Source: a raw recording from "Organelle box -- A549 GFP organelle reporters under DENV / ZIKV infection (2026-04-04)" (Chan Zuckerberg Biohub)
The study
Live human lung adenocarcinoma A549 cells, each well carrying one GFP-tagged organelle marker, were imaged in 3D every 6 h on a spinning-disk confocal, uninfected or with Dengue or Zika virus. The GOLGA2 line has two wells per condition, 18 fields per condition.

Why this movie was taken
It is one field of many in a systematic collection, not chosen for what it shows. It comes from Zika well B6. Left, GFP-tagged GOLGA2, a Golgi marker, as the archive's maximum projection, which may not span the cells' depth; gamma 0.7, fixed contrast, brightest parts can saturate. Right, label-free phase, one plane, reconstructed from brightfield. 0.352 µm per pixel. Five frames, at 0, 6, 12, 18 and 24 h after the first frame; filming began a few hours after virus was added, exact delay and dose not given. No channel reports which cells are infected. Cells can move, divide or detach unseen between frames. No correction for bleaching, drift or focus was added. Fields of one well may overlap and are not independent replicates.

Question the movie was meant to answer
Do the distribution and brightness of the Golgi marker, and the cells' appearance in phase, change over 24 h in a Zika-exposed well, and how does this compare with uninfected and Dengue wells?

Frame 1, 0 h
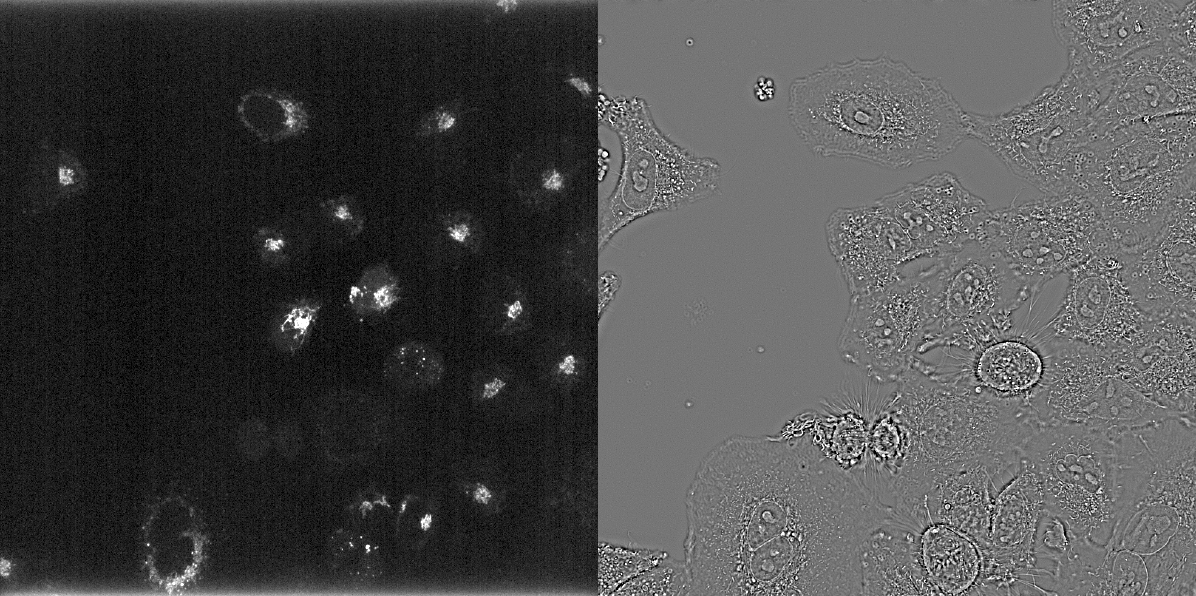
GOLGA2 (GM130) is a matrix protein on the cis face of the Golgi, where it helps tether vesicles arriving from the ER and link stacks into a ribbon. In interphase, microtubules and dynein hold that ribbon beside the centrosome; at mitotic entry, phosphorylation of GM130 and other Golgi proteins helps break it up so it can be shared between daughters. Zika replicates on remodelled ER membranes, and its virions mature through the Golgi, where furin cleaves prM. The experiment asks whether this traffic disturbs Golgi organisation.

At this early stage most of these A549 cells keep an intact Golgi: GOLGA2 forms one compact cluster beside each nucleus, and the spread cells have clear nucleoli and flat, adherent edges. Dispersal already has non-viral explanations. A rounded cell tethered by retraction fibres contains scattered puncta in a diffuse haze, as expected in mitosis, and a second rounded cell lower down also holds fragments. Two very large cells, one apparently binucleate, carry Golgi elements strung around the nuclear region. A rough, contracted pair nearby has only faint diffuse signal; it may be dying or just divided. Marker brightness varies between cells, probably partly through expression. Infection status is unknown, so this is a mixed baseline, not proof of a preinfection state.

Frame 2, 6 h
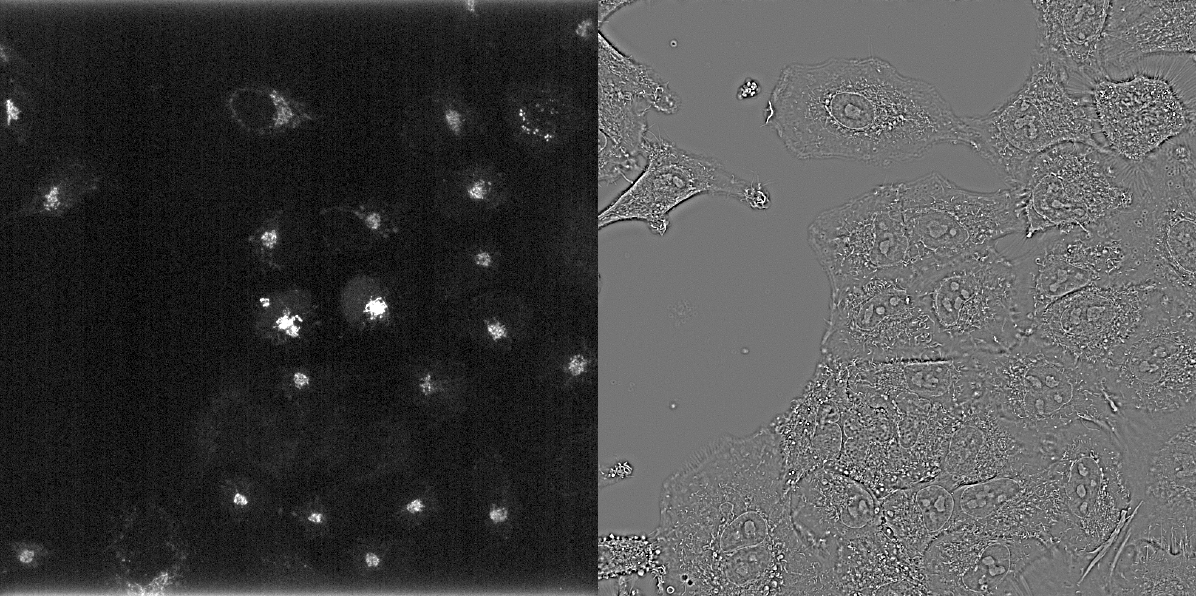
The Golgi has mostly gathered itself back together, which fits cells leaving mitosis. Neither rounded cell remains: spread cells with clear nucleoli occupy both places, and several compact GOLGA2 clusters lie around them, probably daughter-cell ribbons rebuilt as microtubules and dynein carried fragments back to the centrosome. The contracted pair has also given way to flattened, granular cells with very weak marker, so they had more likely just divided than begun dying, though the exchange itself was not filmed.

The two brightest cells, if they kept their positions, have condensed their open Golgi strands into dense masses, one leaving a separate piece across its nucleus. The round haze over the other's nucleus was already present at 0 h and may be excess or soluble marker. The large upper cell has not reorganised: as at 0 h, about 85% of its GOLGA2 signal lies on one side of the nucleus, with a thin chain of elements around the rest.

Near the upper edge, a contracted, rough-surfaced cell newly holds scattered puncta. Mitotic entry, stress or infection could explain it. Most cells remain adherent with compact Golgi, so there is no field-wide fragmentation yet.

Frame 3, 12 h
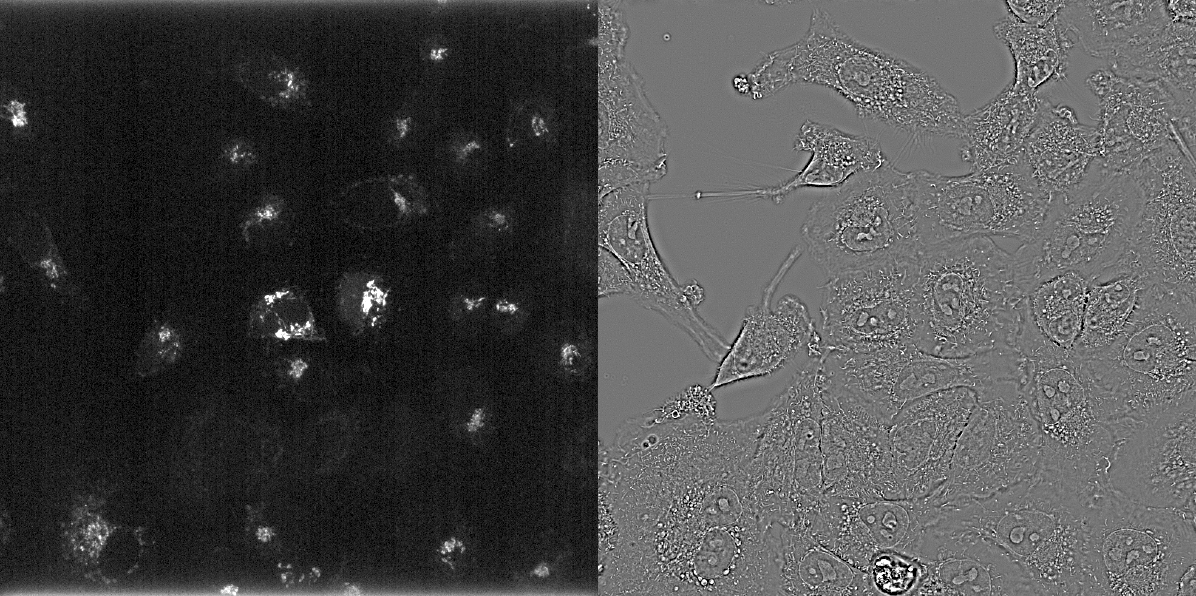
Golgi organisation is loosening in several interphase cells, and in two of them the ribbon is opening around something. Near the bottom and near the upper edge, a rounded, finely granular zone has formed beside the nucleus, which looks flattened or indented against it, and the GOLGA2 ribbon forms loops over or around that zone. In Zika-infected astrocytoma cells the ER condenses into just such a round or toroidal body beside a bean-shaped nucleus, closely associated with centrosome and Golgi (PMC8699624). This is therefore a possible early sign of infection, unproven without a viral marker.

The two brightest cells have reopened the dense masses of 6 h: one carries GOLGA2 on opposite sides of its nucleus, the other a coarse band along one flank. They were open at 0 h too, so reversible remodelling could explain this. The large upper cell has elongated as its Golgi became coarser and more granular.

The cell near the upper edge is apparently the contracted one of 6 h, re-spread with its puncta regathered, which argues against its death. Two small adjacent cells with facing Golgi clusters are probably new daughters.

Cells with long trailing processes now occupy the gap, suggesting migration. In the large lower cell, granules or vacuoles crowd the nuclei beside a loose Golgi; lipid droplets, stress or infection could explain them. A newly rounded, coarse-textured cell near the bottom, with a few puncta, may be dying or dividing.

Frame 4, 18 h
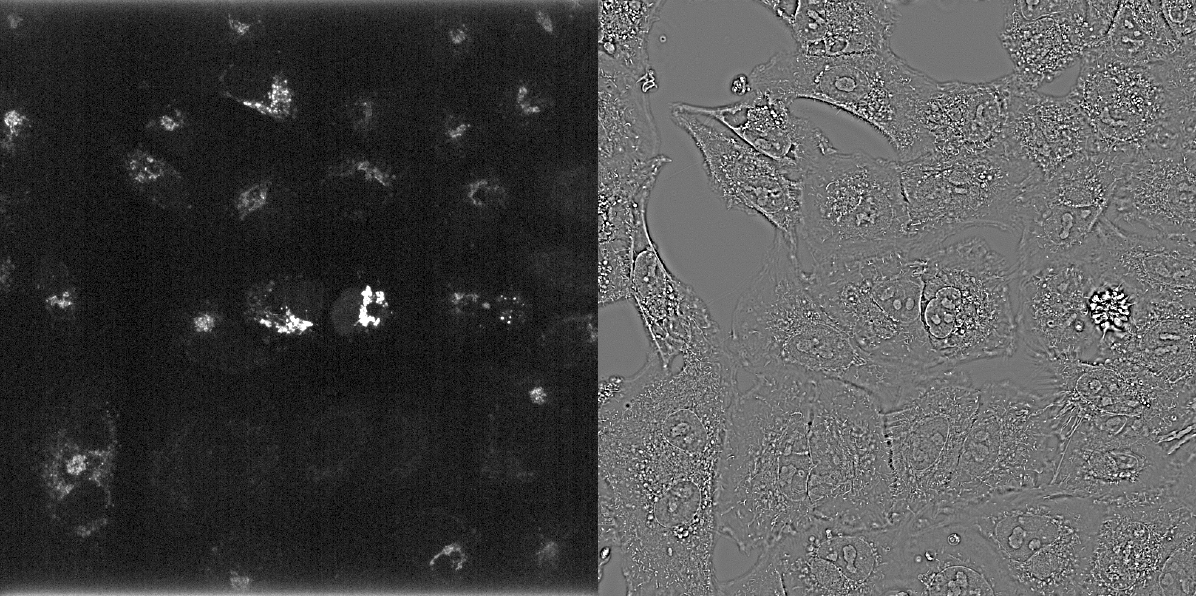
Golgi ribbons are opening into rings and arcs in more cells, and the nucleus is being pushed aside where they do. In one of the two brightest cells the GOLGA2 ribbon now encircles a granular juxtanuclear area, while its nucleus has become lobed and sharply outlined against the far side. Near the bottom, an arc of Golgi caps a smooth rounded zone pressed into a concave nucleus, and weaker open loops appear in several cells in the upper half. Rings and bent nuclei of this kind fit the compact ER bodies described in Zika-infected cells (PMC8699624), but infection is not marked here. Most clusters remain juxtanuclear, yet the median cluster carries about a third less signal than at 0 h.

Gathering continues as well. The other brightest cell has collected most GOLGA2 on one flank, and the large upper cell has drawn its elements into a bright bent mass. In the large binucleate cell a compact core lies between the nuclei with loose elements around them, an arrangement binucleate cells also show in an uninfected well.

One of the two small adjacent cells is probably dying: a coarse, blebbed rounded body occupies its place, with separate GOLGA2 puncta. Apoptotic caspases are known to dismantle the Golgi, but mitosis is not excluded. Its partner's Golgi is looser.

The rounded cell near the bottom is gone, its fate unfilmed. Elongated cells keep advancing, cutting the bare area from about 7,800 to 4,400 µm².

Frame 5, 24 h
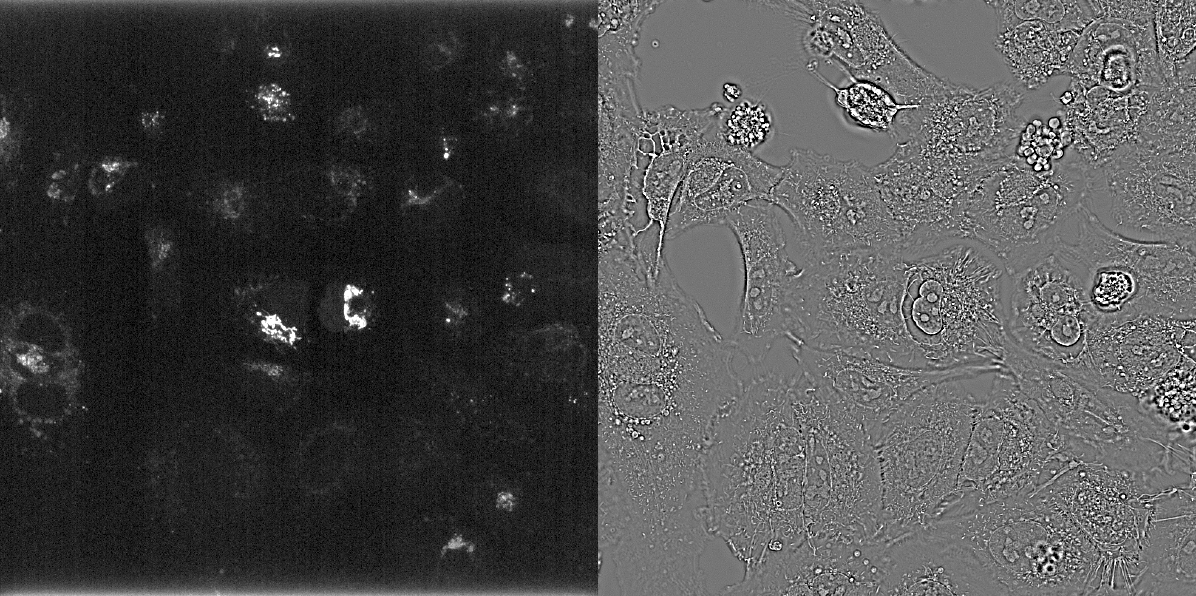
Cell death or severe stress now becomes conspicuous, and the Golgi of many survivors is weaker and more spread. The rounded body suspected of dying at 18 h has persisted, slightly smaller and smoother-edged with GOLGA2 puncta, which favours death over mitosis. Several more rounded or blebbed bodies have appeared, some with only a small GOLGA2 remnant, as expected if dying cells dismantle the Golgi. Where the large upper cell lay, a rounded, coarse-textured cell hangs on retraction fibres with many bright scattered puncta; it is probably that cell, contracted and dying or entering mitosis.

Most Golgi stay beside the nucleus, but the median cluster carries about half its 0 h signal and has spread from about 2.5 to 3.1 µm in radius of gyration. One brightest cell keeps a dense ribbon on one flank. Its neighbour's ring has opened into a C, and a clear crescent now separates its lobed nucleus from the cell edge. Beside the gap, another cell has Golgi around a granular oval body that dents its nucleus. In the cell near the bottom, refractile vacuoles now fill the zone its Golgi capped at 18 h.

The dying body's neighbour contains a round profile with a nucleolus, more likely a lobe of its own nucleus than engulfed remains. The bare area has stopped shrinking. Zika causes vacuolating, caspase-independent death in some cell types (PMC7508361), but crowding, culture stress or imaging could contribute.

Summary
The interphase Golgi is a ribbon that microtubules and dynein gather beside the centrosome, and GOLGA2 marks its cis side. At 0 h most cells held compact juxtanuclear clusters, while two rounded cells held fragments. By 6 h both had been replaced by spread cells with compact clusters, which fits mitotic disassembly and rebuilding, though division itself fell between frames. From 12 h some ribbons opened into loops, rings or arcs around a rounded granular zone beside the nucleus, and by 18–24 h those nuclei were indented or lobed. The two brightest cells changed ribbon shape repeatedly; by 24 h one held a dense ribbon and the other a C around such a zone. Across the field the median Golgi cluster lost about half its signal over 24 h and spread, although most stayed juxtanuclear. Cells advanced into the gap until about 18 h, then stopped. A blebbed body at 18 h persisted to 24 h, when several more rounded bodies and vacuolated cells appeared and the large upper cell had probably rounded up, so death or severe stress had risen.

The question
Both panels changed, and part of the change exceeds that in the control fields examined. From 0 to 24 h the median cluster signal fell 53% here and 46% in a second field of this Zika well, against 21–31% in three uninfected fields and 26% in one Dengue field. Clusters spread in both Zika fields (radius of gyration 2.5 to 3.1 and 2.2 to 2.6 µm) and slightly in Dengue (2.3 to 2.5 µm), but tightened in all three uninfected fields. Detected Golgi clusters barely increased in Zika (23 to 27, 24 to 25), while they nearly doubled in the others (20–22 to 38–48 uninfected, 30 to 57 Dengue), suggesting reduced net growth, though very dim Golgi escape the count. Coarse rounded or vacuolated cells rose in both Zika fields and even more in Dengue, and little in uninfected fields, so that change is not particular to Zika.

Bleaching and focus should affect all wells alike and may explain the shared part of the dimming, not the difference. The pattern fits infection: GM130 staining becomes diffuse in Zika- and Dengue-infected BHK-21 and Vero cells, although GOLGA2 transcripts rise in BHK-21 cells (PMC8648732), so weaker signal need not mean less protein. Infected cells are unmarked and few wells were compared, so no single cell can be called infected. Nor is death certain from infection: A549 cells given a low Zika dose kept their confluency for six days in one study (PMC7349056), and the dose here is unknown.

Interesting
1. From 12 h, GOLGA2 rings or arcs surround smooth or granular zones that dent the nucleus. In Zika-infected astrocytoma cells the ER condenses into a toroidal or spherical body beside a bean-shaped nucleus, in 23% of infected cells at 12 h and 79% at 24 h, with centrosome and Golgi closely associated (PMC8699624). The zones here are probably such bodies. Moderate confidence. Test with ER, viral envelope and double-stranded RNA staining.

2. In the brightest cells, most clearly one, a round GOLGA2 haze overlies the nucleus at every time, including 0 h, so it need not be a late response. GM130 binds importin α through a nuclear-localisation-like motif (PMC6754406), so surplus protein might enter the nucleus; free GFP or out-of-focus signal could also explain it. Low confidence. Test with z-sections, a DNA stain and GFP immunoblot.

3. At 24 h a rounded body near the upper edge seems enclosed by a spread cell; the body persisting from 18 h lies beside its neighbour instead. Epithelial cells can engulf dying neighbours, and in infected cultures this might clear or pass on virus. An uninfected field shows a similar enclosed body, so it is not specific to infection. Low confidence, since overlap looks similar in one plane. Test with membrane and caspase reporters, viral antigen staining and faster 3D imaging.

